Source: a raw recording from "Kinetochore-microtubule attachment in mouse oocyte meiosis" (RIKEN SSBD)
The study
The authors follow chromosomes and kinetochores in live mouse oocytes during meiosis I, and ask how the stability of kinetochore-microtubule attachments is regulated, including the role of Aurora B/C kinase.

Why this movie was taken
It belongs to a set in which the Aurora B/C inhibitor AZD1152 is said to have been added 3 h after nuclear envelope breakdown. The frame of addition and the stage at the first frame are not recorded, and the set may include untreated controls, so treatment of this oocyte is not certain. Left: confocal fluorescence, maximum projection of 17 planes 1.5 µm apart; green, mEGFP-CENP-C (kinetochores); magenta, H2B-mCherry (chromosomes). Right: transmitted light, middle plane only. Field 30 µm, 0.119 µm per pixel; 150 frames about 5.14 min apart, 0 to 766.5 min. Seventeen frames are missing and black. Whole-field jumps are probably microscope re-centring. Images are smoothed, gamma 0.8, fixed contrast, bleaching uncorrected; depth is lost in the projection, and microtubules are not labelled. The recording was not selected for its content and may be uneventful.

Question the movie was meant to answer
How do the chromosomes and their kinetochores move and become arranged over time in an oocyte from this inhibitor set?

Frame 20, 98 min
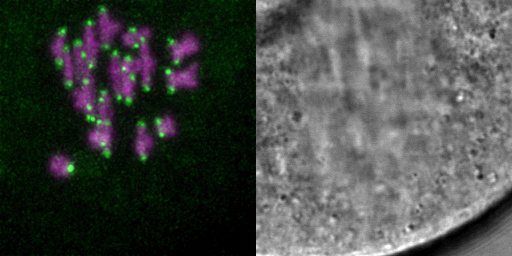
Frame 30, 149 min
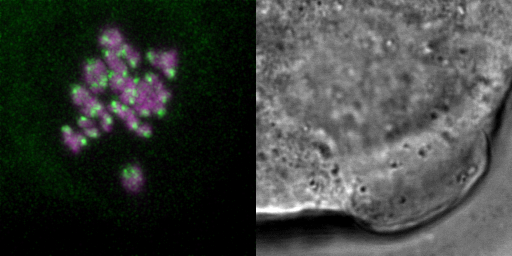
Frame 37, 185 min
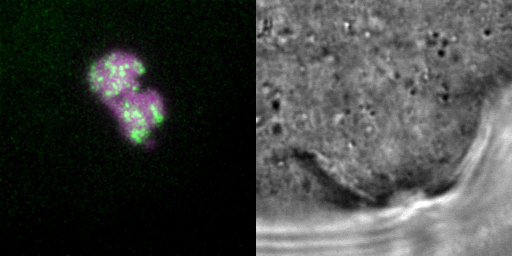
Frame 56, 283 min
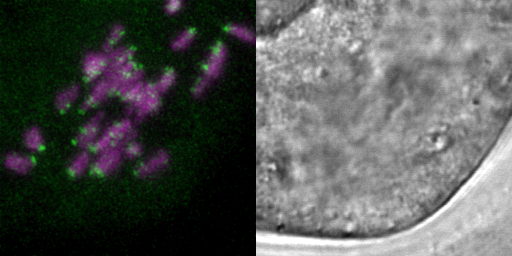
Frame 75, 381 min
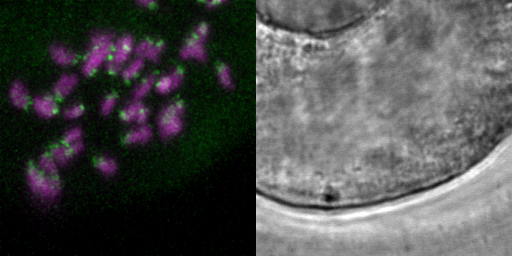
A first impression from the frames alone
One homolog set apparently enters the prospective polar body with chromatin across the neck, then returns to the oocyte. Seen: at 175 min the cortical-side H2B lobe overlaps the bulge in projection and H2B joins the two lobes near its constricted base. By 185 min the bulge is broad and low, by 195 min the sets are parallel plates, and by 216 min they form one mass. Known: loss of Aurora B/C activity can cause polar body retraction, and in other cells chromatin in the division plane can affect abscission. Inference: the failure may have come after the set crossed the furrow plane, so furrow maintenance or chromatin in the neck may be the weak step, rather than spindle placement. The joining H2B could be lagging chromatin or overlap. Only one transmitted-light plane was recorded.

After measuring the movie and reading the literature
Egg pushes out a polar body, withdraws it
In this mouse egg the chromosomes start to separate as a polar body bulges out, but the bulge soon sinks back and both chromosome groups merge again inside the egg; all four eggs opened do this, as already reported for eggs lacking Aurora B/C activity.

Two tests limit this finding before anything else. Whether a chromosome set crossed into the polar body cannot be settled from a projection and one transmitted plane, and what was measured does not favour it in this oocyte: 22-24% of the H2B signal lies beyond the neck at 175 min. In L12, where the bulge is largest, it overlies 88-100% of the chromatin, both sets together, so overlap proves nothing. Whether chromatin truly fills the neck is also unsettled. Blur from two lobes about 1.2 µm apart would give roughly the valley seen (inferred).

What is seen is simpler. The chromosomes elongate at about 165 min, a constricted bulge is present at 175 min, it is low by 185 min, and two plates become one mass by about 206-216 min. H2B length falls from 14.5 to 9.8 µm. At 180 min H2B falls to 0.40 of its earlier level and CENP-C spots to 19 before recovering, so about one set was outside the imaged range or too dim. Refocusing changes the optical cut through the bulge.

The sequence of protrusion, loss of the bulge and rejoining occurs in 4 of 4 oocytes opened, all beginning within frames 31-34. None divides, so there is no comparison. The joining chromatin does not repeat uniformly: L15 and L18 keep broad H2B between the ends, but L12 has only trailing chromosomes and its gap is nearly clear at frame 38, yet it retracts. That speaks against neck chromatin as a required cause.

The best explanation is loss of Aurora B/C activity. Oocytes with both kinases blocked extruded and then retracted the polar body in about 95% of cases, and the authors compared this with AZD1152 (PMC3937256; review PMC4534787). That these four oocytes were treated is inferred from the archive label and their shared behaviour; shared culture or light damage is not excluded. That furrow maintenance is the weak step is also inference. A small share of oocytes with only Aurora C divide despite severe misalignment (PMC11461192), a weak argument against disordered chromosomes alone.

The source paper could not be opened. Its abstract concerns attachment stability, and a citing paper says attachments were scored one hour after inhibitor addition. The movie illustrates a known phenotype in oocytes with labelled kinetochores; nothing beyond that is left as new.

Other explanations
1. Chromatin in the neck causes the failure. Needed test: oocytes with and without neck chromatin, cannot be run. For: L15 and L18 keep broad H2B between the ends, L12 has trailing chromosomes. Against: in L12 the gap is nearly clear at frame 38 (joining level 0.08) and the bulge still retracts; in the main oocyte blur can give the valley seen; Aurora B/C loss affects segregation and cytokinesis together. About 7%.
2. No set crossed the division plane and the bulge is a cortical protrusion beside or over the spindle. Needed test: 3D membrane marker, cannot be run. For: 22-24% beyond the neck line, missing signal at frame 36; in L12 both sets overlie the bulge. Against: in L15 a rough bulge outline covers 32-50% of H2B with no loss of total signal, and one end overlies the bulge in L18, though these too are projections. About 40% for the main oocyte; compatible with the main explanation.
3. Phototoxicity or poor culture. Not testable without controls. Against: chromosomes keep moving for about 9 h afterwards. About 12%.
4. Projection, blur and refocusing. Could produce the apparent neck chromatin and the apparent overlap, and part of the change in bulge shape. Cannot readily explain all chromosomes ending in one unconstricted cell in 4 of 4 (under 3% for that part).
Rivals 2 and 4 concern geometry and are not exclusive with the others.

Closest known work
PMC3937256 (opened), the nearest: same, live mouse oocytes with Aurora B/C blocked begin polar body extrusion, fail cytokinesis and retract it (about 95%), likened to AZD1152. Differs: dominant-negative protein present throughout; kinetochores during rejoining not described in the passages read. Left as new: only 4 further examples with kinetochores labelled, no new principle.
PMC4534787 (opened): review; Aurora C kinase-dead and high-dose ZM447439/AZD1152 give cytokinesis failure in meiosis I; kinase-dead oocytes become polyploid.
PMC3878103 (opened): MKlp2 inhibition blocks polar body extrusion; no chromosome return in passages read.
PMC11461192 (opened): a small share of oocytes with only Aurora C divide despite severe misalignment.
PMC7363986 (opened): describes the source experiment.
PMC8699595, PMC3411112 (not opened; search text): chromatin in the bridge delays abscission through Aurora B in other cells.
PMC2995614, PMC2408935 (not available): CPC and Aurora inhibition in oocytes.

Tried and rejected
My first draft said the gap never clears in any oocyte; L12 valleys of 0.21-0.46 and a joining level of 0.08 contradict that, so it was withdrawn. Overlap with the bulge as evidence of crossing: rejected, since it also includes the egg-side set in L12. Neck chromatin as a predictor of retraction: no divided oocyte to compare. Kinetochores per set: spots overlap, so only the halving at frame 36 is used. Dating drug addition from image jumps: they are oocyte-specific and cluster near anaphase. Bulge ellipses were placed by hand and are rough.

